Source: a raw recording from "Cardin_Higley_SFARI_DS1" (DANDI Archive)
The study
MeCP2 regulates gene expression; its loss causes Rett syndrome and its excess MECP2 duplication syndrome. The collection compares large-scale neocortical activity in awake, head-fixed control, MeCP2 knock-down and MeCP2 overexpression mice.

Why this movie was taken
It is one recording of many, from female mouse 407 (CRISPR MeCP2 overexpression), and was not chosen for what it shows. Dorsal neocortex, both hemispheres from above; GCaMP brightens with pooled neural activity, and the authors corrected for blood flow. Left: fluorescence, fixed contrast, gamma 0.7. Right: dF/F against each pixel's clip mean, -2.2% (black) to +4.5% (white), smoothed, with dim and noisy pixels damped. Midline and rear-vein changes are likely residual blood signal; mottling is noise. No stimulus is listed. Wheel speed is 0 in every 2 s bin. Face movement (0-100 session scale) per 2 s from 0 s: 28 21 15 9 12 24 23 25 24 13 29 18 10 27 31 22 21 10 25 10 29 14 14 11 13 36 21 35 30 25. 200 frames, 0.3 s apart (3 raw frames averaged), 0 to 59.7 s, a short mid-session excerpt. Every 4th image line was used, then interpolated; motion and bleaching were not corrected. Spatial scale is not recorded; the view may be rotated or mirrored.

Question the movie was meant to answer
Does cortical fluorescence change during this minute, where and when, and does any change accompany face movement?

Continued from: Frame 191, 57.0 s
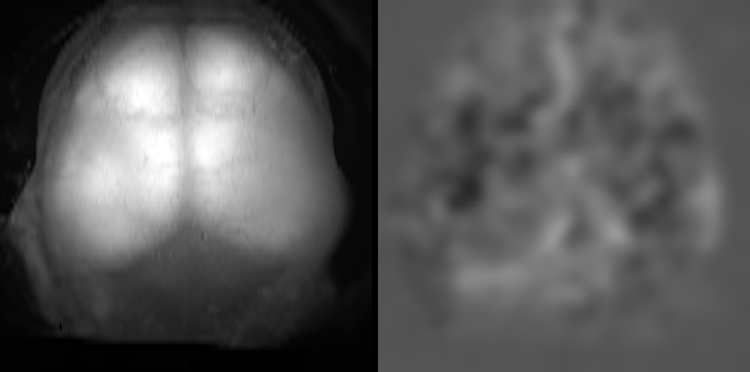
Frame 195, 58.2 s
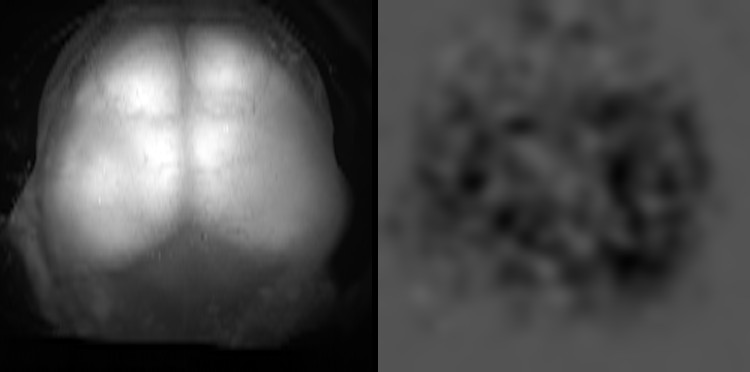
The cortex interrupts its decline with a brief medial rebound, then drops into a deeper, bilateral low. At 57.3 s GCaMP rises to roughly 1-1.5% above average in frontal, medial and posterior cortex while mid-lateral patches stay near or below average. The rise weakens by 57.6 s. By 57.9 s lateral and posterolateral areas on both sides are about 0.5% below average, and by 58.2 s they reach about -1%, with central cortex, probably somatosensory and parietal, near -0.5% and frontal areas closer to average.

Medial networks probably received one last pulse of shared excitation before that drive failed more widely. The rear and midline brightening at 57.3 s may partly be blood signal, but the final low extends well away from the veins, which favours reduced neuronal activity. The shallow, regional low I described at 57.0 s thus becomes widespread after all.

Face movement eases only from 30 to 25, and the fall begins in the higher bin, so this low needs no matching stillness.

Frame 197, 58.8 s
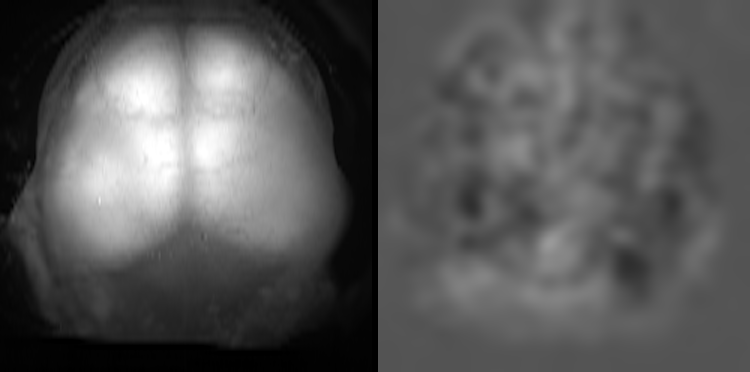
The cortex climbs out of its bilateral low within 0.6 s, so the widespread trough at 58.2 s was brief and not a settled quiet state. At 58.5 s GCaMP recovers above average only beside the posterior midline on one side, while lateral patches on both sides stay clearly low. By 58.8 s frontal, medial and central cortex is near or up to about 1% above average. A lateral patch on each side, probably somatosensory cortex, remains below average, as does a posterolateral patch in one hemisphere, probably visual cortex.

Shared thalamic or corticocortical excitation has probably returned to both, but more strongly to medial and frontal networks, as at 1.2 s; lateral cortex rises in the same frame by somewhat less. The earliest posterior recovery is less certain, because it is one-sided and sits at the midline and rear margin, and may be blood signal; the later spread into central cortex of both hemispheres looks more neuronal, though a brightness change could contribute.

Low and recovery share one face-movement bin (25), so movement cannot be tied to the switch.

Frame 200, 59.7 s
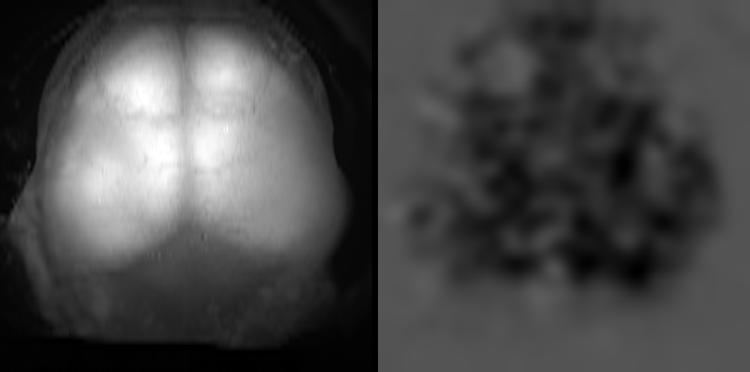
The cortex loses its partial recovery and ends the minute in a low spanning both hemispheres. Medial and central cortex is still slightly above its clip average at 59.1 s while lateral patches stay low. By 59.4 s lateral and posterior areas have sunk further, with central medial cortex holding near average, and by 59.7 s that too has fallen: GCaMP is roughly 1-1.5% low over much of the sheet, apart from a frontal patch in one hemisphere.

Medial cortex falls as steeply as lateral cortex, so shared excitatory drive has probably failed in both, with lateral networks starting from the lower level, as at 29.7-30.0 and 56.7 s. The low extends well away from the veins, which favours reduced firing, though blood signal or a brightness change could deepen it.

The low at 58.2 s, the recovery and this fall share one face-movement bin (25). Over the minute, 2 s averages of cortical signal and face movement do rise and fall together (correlation about 0.6), but the frontal midline strip follows movement at least as well (about 0.7), so neuronal coupling is likely yet not separable from blood signal. Without a matched control, none of it can be assigned to MeCP2.

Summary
Dorsal cortex of this awake, stationary mouse alternated between low and raised activity every second or two, usually in both hemispheres together. GCaMP pools calcium from many cell bodies and neuropil, so these swings probably reflect shared thalamic, corticocortical or neuromodulatory drive waxing and waning, smoothed by indicator decay. The minute began low (0.0 s), rose briefly at 1.2 s, and cycled through further lows and rises (13.2, 15.6, 20.4 s). Some events were regional: anterolateral cortex on both sides at 9.0 s and more strongly at 40.5 s, where one hemisphere led by 0.3-0.6 s; posterolateral patches from 24.6-25.2 s that preceded a broad rise at 27.0 s; and frontal cortex at 33.3 and 49.2-49.5 s. Activity stayed raised from 27.0 to 29.1 s, fell sharply by 29.4 s, and was then mostly subdued, apart from brief broad rises at 36.6-36.9 and 41.4 s, until about 48.6 s. Repeated surges followed at 51.6, 53.4, 54.3 and 55.2 s, strongest medially and posteriorly, before a bilateral low at 59.7 s.

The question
The movie answers this partly. Cortical fluorescence clearly changes, by roughly -1.6% to +3% averaged over cortex away from the large veins. In 2 s averages it follows face movement (correlation about 0.6, higher than any time-shifted alignment; about 0.4 without the last 10 s). The broad rises at 27.0, 29.1, 41.4, 50.7, 54.3 and 55.2 s fall in bins of 27-36. The link is imperfect: the lows at 0.0 and 59.7 s fall in bins of 28 and 25, the 53.4 s surge in a bin of 21, and the 9.0 s event in a bin of 12. The frontal midline strip follows movement at least as well (about 0.7), and the mapped changes track the plain fluorescence so closely that no separate blood correction is evident in them, so blood signal could inflate the coupling. Vessels show no measurable sideways shift, so sliding of the brain is not the main explanation; movement in depth or brightness changes remain possible. One control mouse's clip, which includes running, shows swings at least as large and tighter coupling, so nothing here points to MeCP2.

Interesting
1. Lateral cortex, probably somatosensory, often crosses below average before medial cortex (29.7-30.0, 56.7, 59.4 s), but the two usually fall in the same frame; lateral cortex simply starts lower. A common drive may reach medial networks more strongly. Moderately sure of the pattern, unsure of cause, since dim edges are damped. Test with atlas-registered lag analysis at full frame rate, then thalamic silencing.

2. Events start in different places: posterolaterally at 24.6-25.2 s, anterolaterally at 9.0 and 39.6-40.5 s, laterally then frontally at 46.5-49.5 s. Cortex may have several internal initiation sites, with the callosum recruiting the opposite side; in other awake mice, callosal activity supports interhemispheric correlation in quiet wakefulness (PMC8253780). Moderate confidence for the repeated anterolateral event, low for the rest. Test by clustering many onsets with reflectance controls, then callosal silencing.

3. Some events begin within low face-movement bins (24.6-25.2, 39.6, 46.5-49.5 s), and cortical signal correlates with movement in the next bin (about 0.5) but not the previous one. Arousal-related drive could build before the face moves, or short twitches could be averaged away; cholinergic and noradrenergic axons track whisker movement across dorsal cortex in other mice (PMC10238096). Low confidence. Test with frame-rate face video, pupil tracking and neuromodulator sensors, comparing lags in control, knock-down and overexpression mice.

